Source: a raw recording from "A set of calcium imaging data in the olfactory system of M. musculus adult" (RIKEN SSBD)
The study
In vivo two-photon GCaMP imaging at several levels of the adult mouse olfactory system, comparing activity during nasal airflow (natural breathing, artificial sniffing or continuous flow) and during odors at several dilutions.

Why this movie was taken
It is one of many recordings, mostly narrow strips scanned at about 28 Hz to follow single sniff cycles. A living, tracheotomized mouse expresses GCaMP3 (brighter when calcium rises) in olfactory bulb mitral/tufted cells; that these are dendrites in glomeruli is inferred. Odor: guaiacol 1:1000 (inferred from the file label), for 12 s. Stimulus times are not recorded; onset near 55 s, hence offset near 67 s, is inferred from sampled trials of the series. Artificial sniffing is inferred at one cycle per 0.6 s. Both panels show the same 326 x 24 µm strip, 0.66 µm per pixel. Top: fluorescence in gray, lightly smoothed. Bottom: dF/F against the mean of 48-53 s, 4 µm blur: black no change, red +30%, yellow +80%, white +150% or more, blue -25%, cyan -50%. 297 frames, 0.094 s apart, each the mean of 3 scans, cover 48.0-75.9 s of an 81 s recording. No motion or bleaching correction; detector offset not subtracted.

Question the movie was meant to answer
Does fluorescence in this strip change around the odor period or with the sniff cycle, and if so where, when and in which direction?

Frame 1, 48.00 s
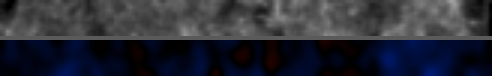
This strip probably crosses several glomeruli of the mouse olfactory bulb, where the apical dendritic tufts of mitral and tufted cells receive input from olfactory sensory neurons. In this system, axons from sensory neurons expressing the same odorant receptor converge on a glomerulus and excite the tufts with glutamate, while periglomerular and short-axon cells shape or suppress that drive. GCaMP3 in the mitral/tufted cells brightens as calcium enters during synaptic excitation and spiking. Because the mouse is tracheotomized, nasal airflow can be driven separately from breathing. Airflow alone can activate some sensory neurons mechanically, so glomeruli may follow the sniff before any odor arrives. Guaiacol, expected near 55 s, will test which glomeruli are excited, inhibited or unaffected on top of that rhythm.

For now the tissue is in its pre-odor state. The resting GCaMP3 signal is a mottled, nearly continuous neuropil, with darker gaps that may be vessels, cell bodies or borders between glomeruli. Calcium sits slightly below its 48-53 s mean in much of the strip, most clearly toward one end, and slightly above it in a few small central patches. These weak differences could reflect sniff phase, spontaneous activity or noise; one frame cannot separate them.

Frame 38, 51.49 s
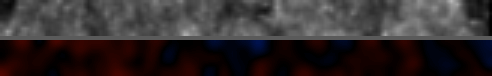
Before any odor, mitral/tufted calcium already follows a fast rhythm, most likely because each artificial sniff pushes air over the receptor neurons. Both end compartments rise and fall together about every 0.6 s, peaking near 48.4, 49.0, 49.55, 50.2, 50.8 and 51.35 s and swinging between roughly 5-9% below and 2-13% above their mean. The weak deficit at 48 s was one low of this cycle. The period matches the presumed sniff, and rhythmic airflow without odor is known to lock sensory neurons, partly through mechanosensation (PMC7378796).

The drive differs between compartments. The middle barely moves (about 1-3%), and the compartment beside the bright one varies by about 3%, apart from a rise of 7% at 49.5-49.6 s. Sharp steps in rhythm strength at the dark gaps favour reading these compartments as glomeruli with different receptor input. Sideways tissue movement at this rhythm is under 0.1 µm, too small to explain the swings; a tiny focus change is harder to exclude. By 51.5 s the ends are falling from another peak, so an odor response must stand out from this cycle.

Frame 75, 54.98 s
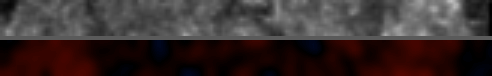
The airflow rhythm continues, and what look like single bursts are its stronger pulses. The bright end compartment swings on every cycle; its largest pulse so far climbs from 11% below its mean at 52.24 s to about 14% above it at 52.5-52.6 s, almost throughout its extent, and is back at baseline by 53.0-53.3 s. The opposite end peaks on the same cycle but only at 4%, and gives its own largest pulse (11%) at 53.84 s. It then keeps cycling, to -4%, +8%, -8% and, by 54.98 s, +7%, rather than staying raised. The tissue between shows only a few percent.

All the compartments peak within about 0.02 s of each other, as expected if one airflow pulse drives them together, while the size of each pulse varies by glomerulus. In other work mitral cells of one glomerulus are electrically coupled and fire in a correlated way (PMC3459005), which could help each compartment respond as a whole.

At 54.98 s both ends are at an ordinary sniff peak, so nothing can yet be credited to guaiacol.

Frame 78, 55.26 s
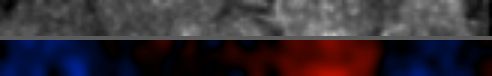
One glomerulus begins to respond out of step with the others, probably as the first guaiacol-laden air reaches its receptor neurons. At 55.16-55.26 s both end compartments are falling into an ordinary low of the airflow rhythm, to about 4-7% below baseline. The compartment beside the bright end compartment, instead of sharing that low, goes from -2% to about 13% above baseline in one frame. The rise fills it and stops at the dark gap, as expected if tufts sharing one receptor input are excited together.

These opposite changes argue against a whole-field brightness change. They need no inhibition of the end glomeruli, since a low of this depth has occurred on nearly every earlier cycle.

The timing fits the inferred odor onset. The rise already exceeds this glomerulus's own pre-odor pulses (at most about 7%), but it only matches the largest pulses of its bright neighbour; persistence or recurrence with sniffs is needed to make it a convincing odor response.

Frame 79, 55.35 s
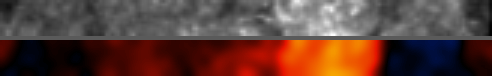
The glomerulus beside the bright end compartment is now strongly excited. Its mitral/tufted calcium climbs from about 13% to about 49% above baseline in 0.09 s (40-58% across most of it), far beyond anything before the odor. Convergent receptor input, amplified by glutamate spillover and electrical coupling among the tufts, probably drives this steep rise; because GCaMP3 reports calcium with a delay, firing likely began earlier. The centre of the glomerulus is strongest, and its two sides rise together.

The end neighbour is about 3% below baseline across a sharp border, no lower than in its usual low between airflow pulses, so excitation is not spreading that way and inhibition is not evident. On the other side, the nearest tissue rises to about 17% and the middle to about 9%, through weaker receptor input or, close to the leader, out-of-focus light. The opposite end recovers to baseline as its next airflow pulse begins. Guaiacol is now the likelier trigger, though persistence is untested.

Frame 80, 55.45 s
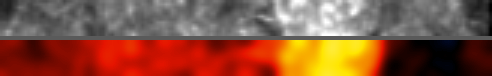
Mitral/tufted excitation now extends to most of the strip, with the leading glomerulus still ahead. Its calcium climbs further, to about 60-90% above baseline. In the same 0.09 s, the middle rises from roughly 10-20% to about 25%, and the opposite end from baseline to about 16%, more than any of its airflow pulses before the odor. The strip was therefore recruited with different delays, probably because glomeruli differ in receptor sensitivity to guaiacol or in their response to airflow; lateral excitation through external tufted and short-axon cells is possible.

Out-of-focus light cannot explain most of this: the rise reaches over 100 µm away and does not fall off steadily with distance, while the adjacent end glomerulus stays near baseline across a sharp border. That neighbour is only just leaving the low of its airflow cycle, at about 2%. Whether it is late or unresponsive cannot yet be told; weak receptor input, a longer latency or local inhibition could each hold it back.

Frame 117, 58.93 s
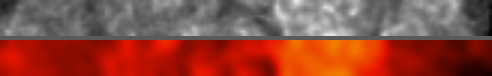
The odor response is a train of pulses, one per sniff, riding on a raised level. The leading glomerulus peaks at about 87% above baseline at 55.54 s, 102% at 56.1 s and 88% at 56.7 s, then at 70-75% on each of the next three sniffs; between them its mitral/tufted calcium falls to lows that sink from 62% to 33%. At 58.93 s it is midway up the next pulse. Pulses 0.6 s apart for more than 3 s make sniffed guaiacol the likely drive. The decline after the second sniff fits receptor-neuron adaptation, presynaptic inhibition of their terminals or feedback from periglomerular cells; glutamate input to these cells can itself adapt over successive inhalations (PMC8059884).

The other glomeruli join from the first sniff but later in each cycle. The end neighbour reaches 23% by 55.63 s and then 31-39% at its peaks, about 0.14 s after the leader; the opposite end reaches 44% at 56.86 s, and the middle 59% at 56.25 s. Before the odor they all peaked almost together, so guaiacol has spread their timing, with the leader first.

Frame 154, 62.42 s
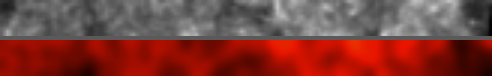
Sniff-by-sniff drive to the leading glomerulus holds up well, with only slow adaptation. Its pulses still reach about 65% above baseline at 59.1 s and 59-63% on the sniffs up to 62.1 s, and between them its mitral/tufted calcium falls to about 26-32%. The level at 62.42 s, about 26%, is one of these lows, not a loss of drive. Most of the early decline is therefore over; continuing adaptation of receptor neurons or inhibition of their terminals removes only a few percent more.

The end neighbour pulses too, from lows of about 14-20% to peaks of 22-33%, largest at 59.85 s, following the leader by roughly 0.15-0.2 s. At the leader's lows the two are almost level, and at its peaks they differ by some 40%. The middle is less regular: its pulses vary from about 22% to 42%, as if its input or local inhibition changed from sniff to sniff, while the far end follows every sniff at about 30% and slowly weakens.

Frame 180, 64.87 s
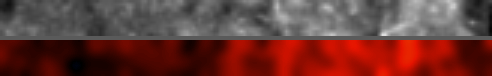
Every sniff still drives a pulse in the leading glomerulus. Its mitral/tufted calcium peaks at about 61% above baseline at 62.70 s and at 54-55% at 63.3, 63.9 and 64.5 s, falling to about 22-24% between them and again at 64.87 s. The peaks are about 0.6 s apart, the same period as the airflow rhythm before the odor, so receptor drive arrives once per sniff. Its peaks remain well below the early 102%, so some adaptation has occurred.

The end neighbour runs late rather than being silenced by the leader. Its peaks (18-32%) come about 0.2-0.3 s after the leader's, near the leader's lows, and it sinks to about 9-14% as the leader rises. At a 0.6 s cycle such a lag looks almost like opposite phase. Later receptor input or feedforward inhibition that delays firing could produce it; the stable, sharp border argues against a shared focus shift. Its pulses are also uneven, weak at 64.0 s and strongest at 64.7 s, whereas the leader's are nearly equal.

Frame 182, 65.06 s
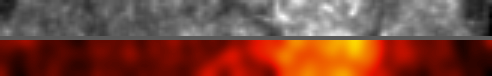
The leading glomerulus fires its next sniff pulse, as guaiacol again reaches its receptor neurons. Its mitral/tufted calcium climbs from about 23% above baseline to 35-48% at 64.97 s and 45-63% at 65.06 s. The rise fills the glomerulus and stops sharply at the dark gap, as expected when tufts share receptor input and are coupled. It starts about 0.6 s after the previous upstroke and reaches a similar height, so drive is well kept about 10 s into the odor.

The adjacent end glomerulus falls over the same two steps, from about 23% to 15%. Calcium decaying after its own, later input of the previous sniff would look like this, though lateral inhibition could add to it. Tissue just toward the middle rises with the leader, from about 16% to 22%, through shared input, processes reaching out of the glomerulus or out-of-focus light. The opposite end has barely begun to rise, so the leader again goes first.

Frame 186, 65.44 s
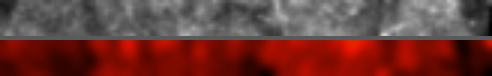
The leading glomerulus completes this calcium pulse, and neighbouring glomeruli follow with delays, as expected if each sniff recruits them at different latencies. Its mitral/tufted calcium stays at about 50% above baseline until 65.15 s, then falls to about 21% by 65.44 s. Such a fast fall suggests that excitation ended soon after the peak, since GCaMP3 itself needs a few hundred milliseconds to dim.

A middle compartment jumps from about 13% to 24% at 65.15 s, peaks near 27% at 65.25 s, then subsides. It stops at a dark gap, beyond which the tissue does not join the jump. The opposite end rises to about 16%, peaking near 65.25 s. The adjacent end glomerulus recovers to about 21% by 65.34 s as the leader declines, roughly 0.2 s behind it. A delayed input of its own explains this most simply, though release from inhibition also fits. The sequence, leader first, then the middle and far end, then the end neighbour, repeats the order seen on earlier sniffs.

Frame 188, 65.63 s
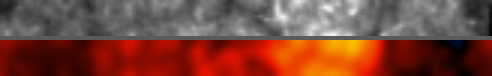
The leading glomerulus fires its next pulse on schedule, supporting sniff-by-sniff drive from its receptor neurons. Its mitral/tufted calcium rises from about 21% above baseline to 32% at 65.53 s and 50% at 65.63 s, nearly repeating the previous upstroke in size and speed. The two upstrokes begin about 0.57 s apart, within one frame of the presumed 0.6 s cycle. Excitation is slightly stronger toward the end neighbour than toward the middle (about 52% against 47%), but both sides rise together, as expected of coupled tufts sharing one input.

The adjacent end glomerulus falls from about 16% to 8%. The far end also weakens, from about 11% to 7-9%, though it does not border the leader. Calcium decaying after the previous sniff could therefore explain both falls, but local inhibition may still deepen the neighbour's. The tissue toward the middle rises to about 20-25%.

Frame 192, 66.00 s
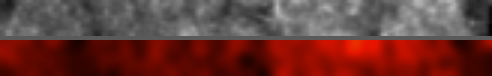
Each sniff cycle still seems to recruit the glomeruli in a staggered order, with the adjacent end glomerulus among the last. The leading glomerulus holds its pulse at about 50% above baseline until 65.72 s, then its mitral/tufted calcium falls to about 22% by 66.00 s, close to its level one sniff earlier. As excitation ends there, GCaMP3's own decay probably sets much of this slope.

The far end rises from 9% to about 20% at 65.81 s and then weakens. The end neighbour climbs last: its leader-facing side begins at 65.81 s, and most of it reaches about 18% by 65.91 s. That quick rise needs new calcium entry, so slow decay alone cannot explain its cycle; later receptor input or rebound as inhibition lifts would fit.

The middle compartment also pulses on this sniff, but more weakly, peaking near 22% at 65.72 s against 27% on the sniff before, and is back to about 12% by 66.00 s. Its recruitment varies between sniffs.

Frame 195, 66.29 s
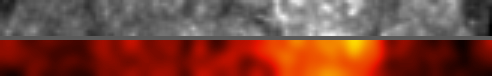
The leading glomerulus receives another full pulse of excitation, so sniff-by-sniff receptor drive remains strong shortly before the inferred odor offset near 67 s. Its mitral/tufted calcium barely rises at first, to about 24% above baseline at 66.10 s, then jumps to 42% at 66.19 s and 50% at 66.29 s. The steep phase comes roughly 0.6 s after the previous one, and the pulse is about the same size, so adaptation is weakening successive responses very little now. Both sides of the glomerulus rise together, the side facing the end neighbour again slightly stronger.

The end neighbour falls from about 18% to 11-13%, mostly by 66.10 s, before the leader's steep rise. This favours calcium decaying after its own late input over inhibition triggered by the leader, although GCaMP3's delay could hide earlier firing. Tissue toward the middle rises modestly, to about 20%, consistent with weaker or later input.

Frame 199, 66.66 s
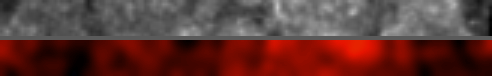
The leading glomerulus ends this pulse on schedule as excitation lapses between sniffs. Its mitral/tufted calcium is about 46% above baseline at 66.38 s, then falls steeply to about 21% by 66.66 s, level with its two previous lows. The side facing the end neighbour stays slightly higher, as expected if its tufts receive stronger input. The next steep upstroke is due only near 66.76 s, so this low cannot be taken as loss of the odor.

The other glomeruli again lag the leader. The far end reaches about 16% near 66.4 s, and the end neighbour about 17% at 66.47 s, both roughly one sniff after their last peaks. Both then sink, to about 6% and 10% by 66.66 s, in the gap before the next sniff. The end neighbour peaks while the leader is still falling and then falls with it, as a delayed input of its own would produce; lateral inhibition is not needed.

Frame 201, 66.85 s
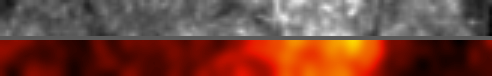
The leading glomerulus receives its next pulse on time, so guaiacol is still reaching its receptor neurons. Its mitral/tufted calcium climbs from about 21% above baseline to 38% at 66.76 s and 49% at 66.85 s. This steep rise comes about 0.57 s after the last and reaches the same height, so receptor drive has not visibly weakened just before the inferred offset. The side facing the end neighbour is again somewhat stronger, but the two sides rise together.

The end neighbour, already low, drifts to about 7%, with no abrupt drop as the leader rises; calcium decay after its own late input is enough to explain this. Tissue just toward the middle rises to about 20-33% near the leader, in time with it, through weaker shared input or out-of-focus light, while the middle and far end stay near 10-12%. Pulses persisting well after 67 s would point to airflow or lingering odor.

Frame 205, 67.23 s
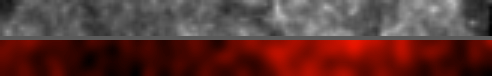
The leading glomerulus finishes this pulse as excitation lapses between sniffs, so the inferred odor offset near 67 s has not yet been tested. Its mitral/tufted calcium is still about 49% above baseline at 66.95 s, then falls to 39% at 67.04 s and 19% by 67.23 s, close to its recent lows of 21-22%. GCaMP3's decay probably sets much of this slope. The next steep upstroke is due near 67.33 s; a missing or weaker one would suggest that guaiacol is clearing.

The far end and end neighbour again peak late, each at about 16% near 67.05 s. The end neighbour climbs from about 7%, mainly on its leader-facing side, and its rise begins while the leader is still strongly active, which fits delayed receptor input better than rebound from inhibition. The middle compartment gives almost no pulse on this sniff and sinks from about 12% to 6%, where earlier sniffs lifted it to 20% or more. Its drive is weakening, or varies too much from sniff to sniff to tell.

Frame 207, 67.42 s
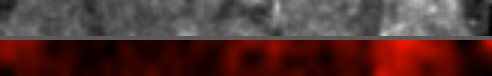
The leading glomerulus misses its next sniff pulse, the first sign that guaiacol drive to its receptor neurons is ending. The steep rise was due near 67.33 s. Instead, its mitral/tufted calcium keeps falling, from about 19% above baseline to 11% at 67.32 s and 8% at 67.42 s, clearly below every low since the odor began. Its tufts are probably no longer excited, leaving GCaMP3 to decay. The timing fits the inferred odor offset, but a late or skipped sniff needs the next cycle to exclude.

A skipped sniff already looks unlikely, because the end neighbour is starting a new rise, from about 12% to 18%, strongest on its leader-facing side and stopping at its dark border. The far end also begins to recover from its low. The neighbour's upstroke comes slightly earlier in the cycle than during the odor, as if its delay were shortening. That would fit airflow drive without guaiacol's delaying effect, or release from inhibition by the now quiet leader. The middle stays low.

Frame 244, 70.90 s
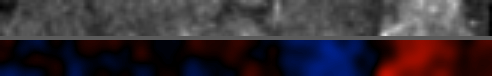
Guaiacol drive to the leading glomerulus has ended, and an undershoot replaces it. Its mitral/tufted calcium passes below baseline near 67.8 s and settles about 7-10% down through 70.90 s, with almost no sniff pulses left. The sniffs continue, because the far end and the end neighbour still pulse every 0.6 s. Adapted receptor input, lingering granule or periglomerular inhibition or cell hyperpolarization could hold it down; in other work, suppressed calcium in these cells usually goes with reduced glutamate input (PMC8059884). Bleaching is unlikely, because the middle returns only to baseline.

The end neighbour jumps to 45% at 67.7 s and keeps pulsing, with peaks of 30-38% and lows of about 20-25%, before sinking to 14% at 70.90 s. Its pulses are about as large as before the odor, so a raised level has been added beneath an ordinary airflow rhythm. An off-response, known in some of these cells (PMC6397952), or release from lateral inhibition could supply it.

A thin process at the leader's middle-facing border, probably one dendrite, rises to about 25% by 68.5-69.2 s and fades by 70.3 s. The same rise after offset in repeat trials makes a focus accident unlikely.

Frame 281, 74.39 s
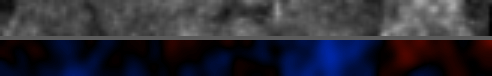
The end neighbour's after-response winds down sniff by sniff, while the leading glomerulus stays suppressed more than 6 s after its last odor pulse. The neighbour still pulses about every 0.6 s, but its peaks shrink from 30% above baseline at 71.3 s to 19%, 16% and 12% by 73.1 s and about 8-11% afterwards, with lows near baseline from 73.3 s. Its raised level is therefore ebbing while the airflow rhythm beneath it persists.

The leader remains roughly 6-11% down even as the neighbour quiets, so ongoing inhibition from that neighbour is unlikely to be what holds it. Reduced airflow or spontaneous drive after receptor adaptation, or lingering local inhibition, could. Bleaching can explain little of it: the middle is back at its own baseline, and an earlier trial of this strip ends with the same deficit, which is gone before the present odor.

The far end keeps its rhythm too, from about 8% below to 5-10% above baseline. Its dips at 72.70 and 73.3 s are lows of the sniff cycle.

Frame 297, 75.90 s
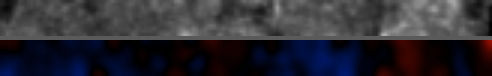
With guaiacol drive gone, the end glomeruli are back to the airflow rhythm they showed before the odor. The end neighbour's mitral/tufted calcium pulses to about 13% above baseline at 74.86 s and 8% at 75.43 s, with lows near zero. The far end rises in step with it, to only 1-2%, and dips to about -10% at 75.15 and 75.7 s. The two peak nearly together again, unlike during guaiacol, when the end neighbour ran late. The rhythm's period has stayed at 0.6 s throughout, so shared sniff-driven input is the natural explanation; sideways tissue movement is far too small to produce it.

The leader stays roughly 5-9% down, almost 9 s after its last odor pulse. Its remaining ripple is only about 1%, weaker than its already small pre-odor one, so it has lost airflow drive as well as resting calcium. Receptor adaptation outlasting the odor would explain both; lingering inhibition remains possible. The undershoot has not recovered by the end.

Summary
In an olfactory bulb glomerulus, mitral and tufted cell dendrites receive converging input from sensory neurons sharing one receptor, so each glomerulus can respond as a unit. From 48 to 55 s, the two end glomeruli already pulsed together every 0.6 s, by about 5-14% either way, most likely driven by airflow. At 55.26 s one glomerulus switched on ahead of the rest, reaching about 75% above baseline by 55.45 s and 102% at 56.1 s. It then fired a pulse on every sniff, about twenty in all, its peaks adapting to about 50%. The other glomeruli joined from the first sniff but peaked later in each cycle. The pulse due near 67.33 s was missing. The leader then fell to 5-10% below baseline and stayed there through 75.90 s, almost without rhythm, whereas the end neighbour jumped to 45% at 67.7 s and pulsed on a raised level that faded by about 73 s.

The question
Yes, on both counts. Calcium rises in most of the strip around the inferred odor period, most strongly in one glomerulus (from 55.26 s), which drops out at 67.32-67.42 s and undershoots while its end neighbour stays raised. Calcium also follows a steady 0.6 s rhythm before, during and after the odor: in the end glomeruli throughout, and strongly in the leader only during it. Before the odor the glomeruli peak within about 0.02 s of each other; during it the leader runs about 0.12 s ahead of the far end and 0.14-0.2 s ahead of the end neighbour. Three other trials of this strip show the same onset, undershoot, after-response and lags. Sideways movement is too small to explain the rhythm, and bleaching cannot account for the undershoot. Stimulus and airflow times are not recorded, so guaiacol as the cause and locking to sniffs remain inferences, though strong ones.

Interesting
1. The end neighbour's calcium rises as the leader falls silent and stays raised for about 5 s, yet its sniff pulses are no larger than before the odor. A sustained off-response or release from lateral inhibition could add such a level. The effect repeats across trials; the mechanism is uncertain. Timed odor, imaging receptor terminals and blocking GABA receptors locally would help separate these.

2. Guaiacol pulls apart the timing of glomeruli that airflow alone drives together. Timing within the sniff might thus carry odor information. I am confident of the lag, less so of its cause: input latency and feedforward inhibition both fit. Recording airflow and varying odor and concentration would test it, ideally with a faster indicator.

3. The leader loses both resting calcium and nearly all of its small airflow rhythm for at least 8 s after the odor, and recovers before the next trial. Adapted receptor neurons that answer neither odor nor airflow would explain both. Confidence is moderate. Imaging receptor terminals in this glomerulus, with and without airflow, could tell adaptation from inhibition of the mitral and tufted cells.

